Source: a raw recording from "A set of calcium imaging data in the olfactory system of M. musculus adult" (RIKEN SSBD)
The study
Two-photon GCaMP imaging of olfactory sensory neurons and mitral/tufted cells in living adult mice under controlled nasal airflow, varying airflow rate, odor, dilution and periodic versus continuous flow.

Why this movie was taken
It is one trial of a concentration series, not chosen for what it shows. A tracheotomized mouse has GCaMP3 (brighter when calcium rises) in olfactory bulb mitral/tufted cells, inferred to be dendrites in glomeruli. The odor is a mixture containing acetophenone, 1:300 (inferred from the file label; 'Gua' in the file name is not explained and proportions are unknown). Artificial sniffing runs at about one cycle per 0.6 s (inferred). Stimulus times are not recorded; onset near 55 s is inferred from sampled trials of the series. Both panels show the same 509 x 24 µm strip, 0.66 µm per pixel: top, fluorescence (gray); bottom, dF/F against the 48-53 s mean (black no change, red +30%, yellow +80%, white +150% or more, blue -25%, cyan -50%), blurred and clipped at a fixed scale. There are 207 frames 0.106 s apart, each the mean of 3 scans, covering 48.0-69.8 s of a 73 s recording. Motion and bleaching are uncorrected.

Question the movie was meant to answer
Does fluorescence in this strip change around odor presentation or with the sniff cycle, and if so where, when and in which direction?

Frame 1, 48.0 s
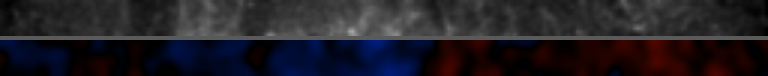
This strip of living olfactory bulb probably crosses several glomeruli, since mouse glomeruli are typically 50-100 µm wide and the strip is about 500 µm long. In each glomerulus, axons of sensory neurons sharing one odorant receptor release glutamate onto the dendrites of mitral and tufted cells, the bulb's output neurons, while local interneurons inhibit them. GCaMP3 in the mitral/tufted cells brightens as calcium enters during excitation and dims when ongoing activity is suppressed. Tracheotomy separates breathing from nasal airflow, so artificial sniffs set when air reaches the nose. In other work, airflow alone can drive sensory neurons mechanically, so sniff-locked activity may exist before any odor. The trial asks how the acetophenone-containing mixture alters that activity.

The network is now in its pre-odor state, about 7 s before the inferred onset. Resting fluorescence shows fine, patchy processes, consistent with dendritic neuropil, with brighter patches that may reflect denser dendrites or more indicator rather than more activity. One half of the strip lies modestly below its baseline mean and the other slightly above. This could mean that neighbouring glomeruli occupy different phases of the sniff cycle, but slow drift or tissue movement could produce the same split, and a single frame cannot separate them.

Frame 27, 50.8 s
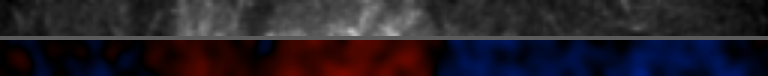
The mitral/tufted dendrites brighten and dim once per artificial sniff, and neighboring territories do so at different times, before any odor is expected. The brighter half of the strip peaks at 48.3, 48.9, 49.6, 50.1 and 50.75 s, close to the inferred 0.6 s cycle, with swings of about 7% either way. The dimmer half swings about 5% with the same period, peaking roughly 0.2 s before the brighter half's next high, so one mostly falls as the other rises. A territory at the end beside the brighter half barely follows.

Reversals this quick make the slow drift I raised earlier unlikely. The border between the groups stays put along a step in resting brightness, probably a boundary between glomeruli. Airflow may therefore excite some glomeruli early in each sniff, while others respond later or are held back by interneurons. The processes shift sideways by no more than about 0.1 µm with the sniff, so only movement along the optical axis could still mimic this. Purified GCaMP3 releases calcium with a half-time near 0.13 s at 37 °C (PMC4630588), fast enough to follow each sniff, though it flattens the swings.

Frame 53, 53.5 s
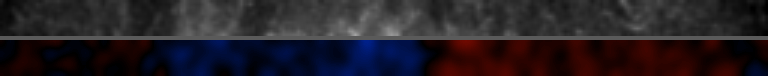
The mitral/tufted dendrites keep their pre-odor rhythm, with no sign yet of a lasting odor response. The brighter half peaks at 51.3, 51.9, 52.55 and 53.2 s and is low again at 53.5 s, rising and falling by about 8%. The dimmer half peaks at 51.7, 52.3, 52.9 and 53.5 s. Each interval is close to 0.6 s, so the swings themselves carry the inferred sniff period.

The two halves are offset by about 0.2 s rather than being strict mirror images: at 52.1 s both sit near or slightly below baseline, and at 53.1 s the brighter half is up while the dimmer half is close to its mean. Glomeruli with different input or inhibition timing would probably produce such offset rhythms. In both halves the fine processes also stand out more sharply in the high phase, which could mean calcium entering those dendrites or tissue moving them into focus. Focus movement locked to airflow therefore remains an alternative, but a single movement would have to sharpen the two halves at different times.

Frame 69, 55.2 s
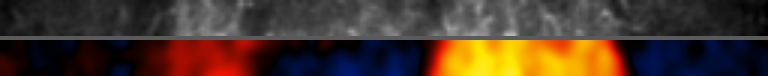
The mitral/tufted dendrites of selected glomeruli have begun a strong, probably odor-driven calcium response. The strip keeps its sniff-locked alternation through 55.0 s. At 55.1 s one territory alone is up about 20%, and by 55.2 s GCaMP3 there has risen by roughly 60-80% across some 125 µm of the dimmer half, enough for one large glomerulus or two neighbors. A narrower patch in the brighter half, about 60 µm wide, has started a step later and gains about 20%.

Sensory axons carrying receptors for a mixture component probably release a burst of glutamate here, depolarizing the dendrites and letting calcium in. The rest of the strip stays within its usual swings, so inhibition cannot be claimed. The size, sharp edges and unmoved processes make tissue movement an unlikely cause of this rise. I treated each half as a unit, but each evidently contains separately tuned territories. The timing matches the inferred odor onset, but no stimulus record confirms it.

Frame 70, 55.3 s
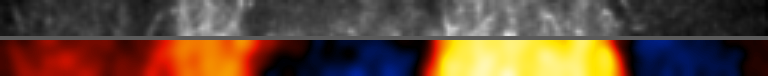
The odor-excited dendrites are still gaining calcium, and the response deepens inside its borders rather than spreading. Within about 0.1 s, GCaMP3 in the large territory climbs from roughly +65% to about +100%, and its weaker side nearly catches up, while its edges stay put. That suits dendritic tufts sharing the same sensory input, boosted by glutamate spillover and electrical coupling known within glomeruli, although GCaMP3's lag would also prolong the rise. It does not settle whether this is one glomerulus or two.

The narrower patch reaches about +50%, still weaker, perhaps because its receptor binds the mixture less well. Beyond it, dendrites near the end of the strip go from baseline to about +17%. These dendrites varied by only 1-2% with the sniff before odor, so this is probably a third territory joining rather than a sniff phase. The tissue between and beside the strong territories stays slightly below baseline. Lateral inhibition is possible, but such dips also occurred before odor.

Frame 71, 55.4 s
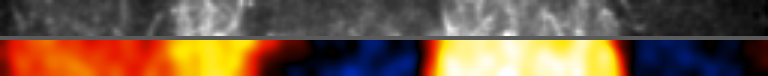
A third group of mitral/tufted dendrites, about 80-90 µm wide at the end of the strip, is now clearly in the response. In about 0.1 s, GCaMP3 there climbs from roughly +17% to +40%, and fine processes brighten in place.

The three territories rose in sequence, about 0.1 s apart: the large one at 55.1 s, the narrow patch at 55.2 s and this group at 55.3 s. Its sensory axons may carry a less sensitive receptor that needs more odor before firing, or early inhibition may have delayed it; one odor onset cannot separate these.

The narrower patch continues to about +75%, and the large territory nears the +150% display limit in places, so its slowing cannot be judged reliably. Dendrites beyond the large territory remain about 5% below baseline although a sniff high was due there at about 55.3-55.4 s. One weak or missing cycle could be early inhibition by the excited neighbors, or simply variation, since their last two highs were also small.

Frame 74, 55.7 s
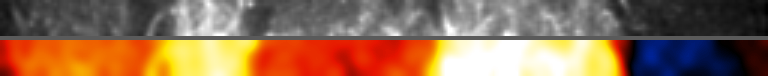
The mitral/tufted dendrites between the narrow patch and the large territory have abruptly joined the response, about half a second after the first territories. They stay slightly below baseline through 55.5 s and begin to rise at 55.6 s. By 55.7 s, GCaMP3 is up roughly 30-40% across almost 120 µm, and their fine processes brighten in place. The nearly simultaneous rise argues against excitation creeping in from a neighbor and suggests shared sensory input to another glomerular territory.

The delay is close to one sniff cycle. These dendrites last peaked at 55.0 s, just before the first territories responded, and their next high was due at about 55.6 s. They may therefore simply have waited for their turn in the first odor-laden sniff, as an alternative to a less sensitive receptor recruited by a second sniff or early inhibition holding them back.

The earlier responders hold or gain slightly, although the large territory is near the display limit. Dendrites on its other side sink to about 8-10% below baseline and have gone a whole cycle without a sniff high, which suggests transient suppression there while recruitment remains selective.

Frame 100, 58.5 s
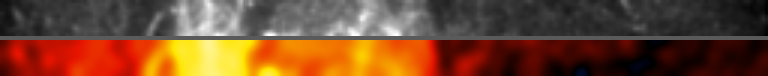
The odor-excited glomeruli now part ways: one falls silent while others fire again with every sniff. In the large territory GCaMP3 stays near the display limit through 56.2 s, then falls to about +55% at 57.1 s, +30% at 57.5 s and roughly +10% by 58.5 s, ending without its former sniff rhythm. The narrow patch stays near +100% on average, so neither bleaching nor a general focus shift explains this. Sensory-neuron adaptation, depolarization block or local inhibition could have silenced this strong responder. In other work, raising odor concentration can turn steady sniff-by-sniff glutamate release onto these cells into a strongly adapting response (PMC8059884).

The territory between them reaches full strength at 56.5 s, then swings between about +45% and +85-90% every 0.6 s, and the patch swings in step. Before odor these two peaked about 0.2 s after the dendrites beyond the large territory; now the highs nearly coincide, so odor has shifted their sniff phase. The late group peaks near +70% at 56.0 s and settles around +30%.

Beyond the large territory, sniff highs have returned, averaging a few percent above baseline, so the suppression at odor onset was brief.

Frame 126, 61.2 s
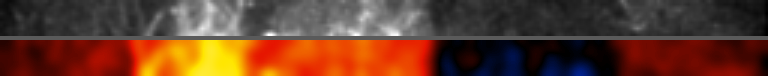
The odor response continues as a regular volley of calcium with each sniff in the sustained glomeruli, while the large one stays silent. In the territory between the narrow patch and the large one, GCaMP3 peaks at +75-80% at 58.9, 59.4, 60.1 and 60.7 s and sinks to +33-42% between, more than twice its pre-odor swing. The narrow patch swings in step between about +65% and +105%, so odor-driven glutamate release probably recurs with every inhalation. The late group peaks some 0.2 s later at around +25-30%, suggesting a different sniff timing. The high due at 61.2 s reaches only about +40% in the middle territory, a first sign that odor drive is weakening.

The large territory's dendrites slip from about +10% to baseline and have lost their sniff rhythm. Since airflow still drives its neighbors, adaptation, inhibition or a block of firing must be holding this glomerulus down. Dendrites just beyond keep their sniff rhythm and creep upward, with highs of about +7% rising to +14%.

A thin process in the dim neuropil just outside the narrow patch has become faintly visible.

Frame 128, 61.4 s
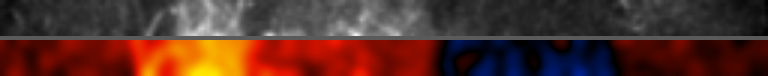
The mitral/tufted dendrites between the narrow patch and the large territory are rapidly losing calcium signal, probably because the latest sniff brought much less odor drive. They should be near a sniff high now, yet the high at 61.2 s reached only about +40% instead of +75%, and GCaMP3 then drops to +32% and +20% within 0.2 s. That is below every trough of the odor period, which stayed above about +33%. A failing high, rather than a deeper trough, suits odor ending or input failing; a rebound within the next cycle would argue against that.

The narrow patch also eases, from about +73% to +60%. Dendrites beyond the large territory fall from +14% to +8%, but they are due to fall in their own sniff cycle. The large territory stays slightly below baseline. The drop is very uneven and the fine processes stay in place, so movement alone is unlikely. The middle signal halves in about 0.2 s, not far from GCaMP3's own unbinding half-time of about 0.13 s at 37 °C (PMC4630588), so calcium entry has probably fallen sharply.

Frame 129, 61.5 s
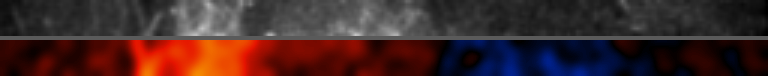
The odor-driven mitral/tufted dendrites keep losing calcium signal together. Within about 0.1 s, GCaMP3 in the narrow patch slips from roughly +60% to +40%, and the territory between it and the large one halves again to about +10%, now far below its earlier sniff troughs. This suits sensory axons releasing much less glutamate, most simply because odor is ending. No rebound has appeared, but less than one cycle has passed since the weak high at 61.2 s.

The silenced large territory is about 5% below baseline. Dendrites beyond it return to near baseline, which is their ordinary sniff low after the high at 61.2 s, so their fall need not share a cause with the collapsing response. The late group drops to about +8%.

The middle territory halves in about 0.1 s, as fast as GCaMP3 is known to release calcium at body temperature. Calcium entry there has probably almost stopped, although a small sniff-phase fall or focus change could add to it.

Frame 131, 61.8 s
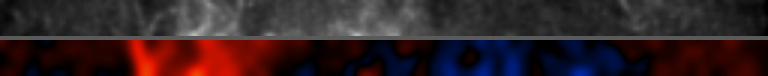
The mitral/tufted dendrites that held the odor response longest are now losing most of it, probably because odor-driven glutamate release is ending. In the narrow patch, GCaMP3 falls in steps from about +40% to roughly +20%, and the territory beside it reaches baseline. About one sniff cycle has passed since 61.2 s without the rebound I proposed as a test, so odor ending now looks likelier, though further cycles are needed. Strong adaptation or inhibition could look the same.

The narrow patch declines unevenly: the dendrites between its two stronger bands drop fastest, to about +15%. They may differ in input or calcium clearance, or belong to a separate glomerulus.

The dendrites just beyond the silenced large territory instead rise to about +5%, on schedule for their next sniff high. Airflow therefore probably continues while the odor drive fails. The large territory stays about 5% below baseline.

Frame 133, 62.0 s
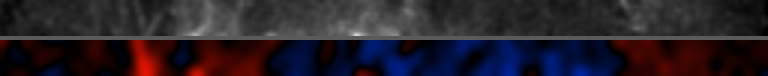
The mitral/tufted dendrites have now given up nearly all of the odor response, probably because their odor-driven sensory input has stopped. In the first 0.1 s, GCaMP3 in the narrow patch's inner band falls from about +20% to +10%; by 62.0 s it is near +7%, with baseline signal beside it. Halving in 0.1 s is about as fast as GCaMP3 can report, so a small sniff-phase fall may add to it.

The patch's outer band, about 15 µm wide, keeps roughly +20-25%. It overlies a fine process in dim neuropil that brightened late in the odor, while another process just beside it fades without moving. A neurite that is still firing or clearing calcium slowly would look like this, although low resting brightness inflates the figure.

The territory beside the patch slips to about -4% with no sniff high, while dendrites beyond the large territory reach +7-8% on schedule. Airflow therefore probably continues, and the dip could be the start of a post-odor low or only a weak phase. The large territory remains near -7%.

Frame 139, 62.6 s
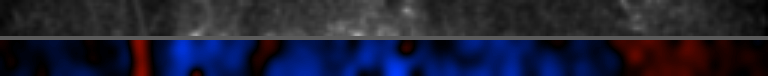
The odor-excited mitral/tufted dendrites are falling below their pre-odor level and have lost their sniff rhythm, while airflow continues. In the narrow patch's inner band, GCaMP3 slides smoothly from about +7% to -11%, and the territory beside it from -4% to -10%, without a swing.

Dendrites beyond the large territory instead fall from about +8% to -4% at 62.2 s and climb to +10% by 62.5 s, a normal sniff cycle. Airflow therefore probably persists, yet no longer modulates the glomeruli that had been strongly driven. A general tissue movement should not vanish from these territories alone. Lingering inhibition, hyperpolarization after strong firing, or weakened sensory release could hold them down. In other work, mouse bulb glomeruli show inverted activity that persists long after odor offset (PMC13066794).

The outer band still holds about +13-20%. One of its two thin processes fades in place as the odor response ends, while the other stays bright, so one neurite may keep firing or clear calcium slowly.

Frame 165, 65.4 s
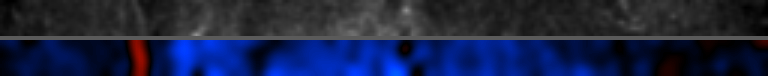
The mitral/tufted dendrites that answered the odor settle into a quiet, low-calcium state, with no rebound and hardly any sniff rhythm over about 3 s. GCaMP3 holds near -15% in the narrow patch's inner band, about -13% in the territory beside it and around -10% in the large territory. Prolonged hyperpolarization, inhibition or reduced sensory release could hold these cells down. The late group is only about 5% down and keeps its fine structure, so a general focus shift or strong bleaching is unlikely, though local drift is not excluded where processes at the edge of the middle territory fade.

Dendrites beyond the large territory keep their 0.6 s rhythm, with highs of +9% at 63.7 s but only about 0% at 64.3-64.9 s and lows down to -10%. Airflow therefore probably continues, while its effect weakens and the mean sinks for a few cycles.

The outer band holds about +15%, and a small spot in the middle territory also stays brighter than before odor. Their fixed positions suit a few neurites or cells that remain active or clear calcium slowly, more than a displaced tissue plane.

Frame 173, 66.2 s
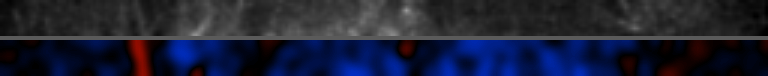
The sniff rhythm is returning to the mitral/tufted dendrites that the odor had silenced. In the territory beside the narrow patch, GCaMP3 lifts from about -15% to -9% at 65.7 s, falls back to -12% and reaches -7% at 66.2 s, the first clear swings since the response collapsed. Dendrites beyond the large territory keep their own cycle, near baseline at 65.5 s, about -9% by 65.8 s, +3% at 66.0-66.1 s and easing at 66.2 s. The spacing is close to 0.6 s, and the middle territory again peaks about 0.2 s after them, as it did before odor. Airflow probably still drives these glomeruli at different phases, although airflow-locked movement remains possible.

The narrow patch's inner band is recovering too, from near -17% to about -7%, wavering on the way, so part of the gain is a sniff phase. Release from post-odor inhibition or hyperpolarization, or recovering sensory release, would restore both the level and the rhythm. The large territory stays near -10% and the outer band keeps about +15%, with no odor rebound.

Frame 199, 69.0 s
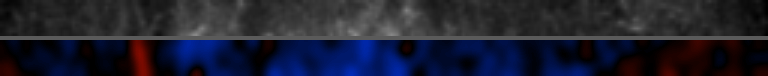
The mitral/tufted dendrites are climbing out of their post-odor low, with the sniff rhythm growing as they recover. In the territory beside the narrow patch, GCaMP3 highs rise from about -6% at 66.3 s to -4% at 67.5 s and -1% at 68.6 s, with lows near -10 to -12% between. The narrow patch's inner band follows, touching baseline at 68.5 s and swinging back to about -7% by 69.0 s. Beyond the large territory the rhythm is steady, with highs of about +5% at 66.6, 67.3-67.4, 67.8 and 68.4 s and lows near -6%. The spacing stays close to 0.6 s, so airflow probably still drives all three.

Because level and rhythm return together, bleaching cannot explain the deficit, which better suits fading inhibition or hyperpolarization, or recovering sensory input. Reversible focus drift remains possible. The large territory recovers least, moving from about -10% to -5 or -6%, with little rhythm, as might be expected of the glomerulus driven hardest.

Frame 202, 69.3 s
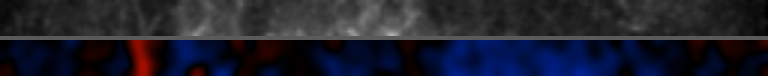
The mitral/tufted dendrites on the two sides of the step in resting brightness are again swinging at different times, as they did before odor, so airflow probably still drives them. In the territory beside the narrow patch, GCaMP3 climbs from about -9% at 69.1 s to -2% by 69.3 s. The silenced large territory dips slightly, from about -5 or -6% to -9%, while dendrites beyond it peak near +7% at 69.1 s and fall to about -2%. That peak comes about one 0.6 s cycle after the previous high at 68.4 s, and the middle territory again follows it by about 0.2 s.

The neighboring territory's near-return to baseline shows that its low was largely reversible, which bleaching cannot be. Its fine edge process and the surrounding neuropil stay in place. The outer band keeps about +15%. No odor response returns.

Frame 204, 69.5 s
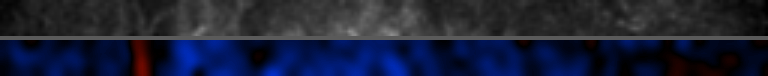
The mitral/tufted dendrites enter another sniff low in the territory beside the narrow patch, so the strip ends much as it began, with a sniff-locked alternation and no odor drive. GCaMP3 there drops from about -2% to -4% at 69.4 s and -10% at 69.5 s. The silenced large territory recovers from about -9% to -6%, and the dendrites beyond it pass their low of about -5% and return to near baseline. Airflow probably still drives sensory input to these glomeruli at different times in each sniff.

The neighboring territory's near-recovery was therefore a sniff high on a mean still about 6% below its pre-odor level. Its fall within about 0.2 s is within what GCaMP3 can follow, and its bright edge process dims in proportion with the neuropil, as a shared fall in calcium would produce, although airflow-locked focus movement could contribute. The narrow patch dips with it, and the outer band stays about 10-15% up.

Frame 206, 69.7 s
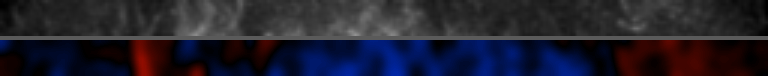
The mitral/tufted dendrites beyond the silenced large territory enter another high sniff phase, without odor drive. GCaMP3 there rises from near baseline to about +6% by 69.6 s and holds at 69.7 s. Following highs near 68.4 and 69.1 s, this fits successive 0.6 s cycles, so airflow probably still paces their sensory input.

The narrow patch's inner band climbs with a slight lag, from about -11% to near baseline. Its neighboring territory instead dips to about -12% at 69.6 s before partly recovering, and the large territory stays about 5-8% down. Describing opposite swings on the two sides of the brightness step was therefore too coarse: individual glomerular territories keep their own phases, and the patch, which peaked with its neighbor before odor, now leads it by about 0.1 s. The inner band's return also argues against bleaching causing its deficit.

The outer band holds about +15%. Airflow-locked focus movement may contribute to these small swings alongside calcium.

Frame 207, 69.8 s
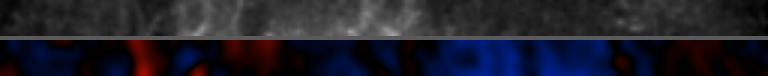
The mitral/tufted dendrites on the two sides of the brightness step swap phase again, still without odor drive. Beyond the silenced large territory, GCaMP3 falls from about +6% to baseline. In the territory beside the narrow patch it climbs from roughly -8% to -2%. That territory's last high was at 69.3 s, about one sniff cycle earlier, so airflow probably still paces both groups.

The narrow patch's inner band reaches baseline, so its post-odor deficit has nearly gone at its sniff highs and bleaching cannot explain it. The large territory remains about 8% down and the outer band about 12% up.

The neighboring territory's edge process brightens within 0.1 s in step with the neuropil around it, as shared calcium entry would produce, though airflow-locked focus movement could add to this swing. The large, territory-specific odor rises remain hard to explain by movement.

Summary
Sensory axons sharing one odorant receptor excite mitral/tufted dendrites within a glomerulus, while interneurons restrain them. Before odor (48.0-55.0 s), most territories swung 5-8% either way every 0.60 s, the artificial sniff period, with neighbors about 0.2 s out of step. At 55.1 s GCaMP3 rose steeply in a large territory (about 125 µm), probably through odor-driven glutamate release; a narrow patch followed at 55.2 s, an end group at 55.3 s and the tissue between the first two at 55.6-55.7 s. Dendrites beyond the large territory missed one sniff high and dipped to about -10% at 55.1-55.8 s.

The large territory, which responded most strongly, fell from 56.2 s to about +10% by 58.5 s and lost its sniff rhythm. The narrow patch and its neighbor instead fired with every sniff, swinging 65-115% and 35-90%, until a weak high at 61.2 s and collapse by 62.0 s, probably because odor ended. For about 3 s the odor-driven territories then sat 10-15% low with almost no sniff rhythm, while the dendrites beyond kept theirs. From 65.5 s, level and rhythm recovered together in the patch and its neighbor, arguing against bleaching and for post-odor suppression or reduced input.

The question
Yes, on both counts, with limits. Fluorescence increases near the inferred odor onset in four territories (55.1-55.7 s) and the last responses collapse at 61.2-62.0 s. Sharp borders and unmoved processes make movement an unlikely cause. A weaker 1:2700 trial of the same strip shows the same territories in the same order, but without recorded stimulus times or a blank trial, attribution to odor remains an inference.

Fluorescence also changes with the sniff cycle: the 0.60 s rhythm explains about 80-90% of the pre-odor variation in the main modulated territories. Sideways movement with the sniff is at most about 0.1 µm, and the rhythm vanishes from odor-driven territories alone, so movement is not the main cause, though focus movement may contribute. Decreases are small: the dip at onset beyond the large territory, which lasts through the odor in the 1:2700 trial, and the low after odor.

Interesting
1. The large territory responded most strongly but was nearly silent by 58.5 s. In the 1:2700 trial it peaked as high but still averaged about +20% at 58.3-60.8 s, with a sniff rhythm, so stronger odor seems to silence it more completely. Others saw glutamate input to these cells adapt more at higher concentration (PMC8059884); depolarization block or inhibition remain possible. Imaging sensory terminals and dendrites together across dilutions would separate these.

2. Odor shifted sniff timing. The patch and its neighbor peaked about 0.2 s after the dendrites beyond the large territory before odor, but nearly with them during odor, and the neighbor's offset returned afterward. The shift is clear here; whether it carries odor identity is a guess. The neighbor's half-second delay at onset may reflect sniff phase or lower sensitivity, since it began later still and weaker at 1:2700. Odor onset at set sniff phases would test this.

3. After odor, rhythm vanished and returned only where the odor had acted, while a thin process beside the patch stayed bright to the end. Inverted activity outlasts odor in other mouse recordings (PMC13066794). The process lit up at the same place in the 1:2700 trial, suggesting persistent calcium in one neurite or a reproducible focus change. A calcium-insensitive reference fluorophore and recorded airflow would decide.

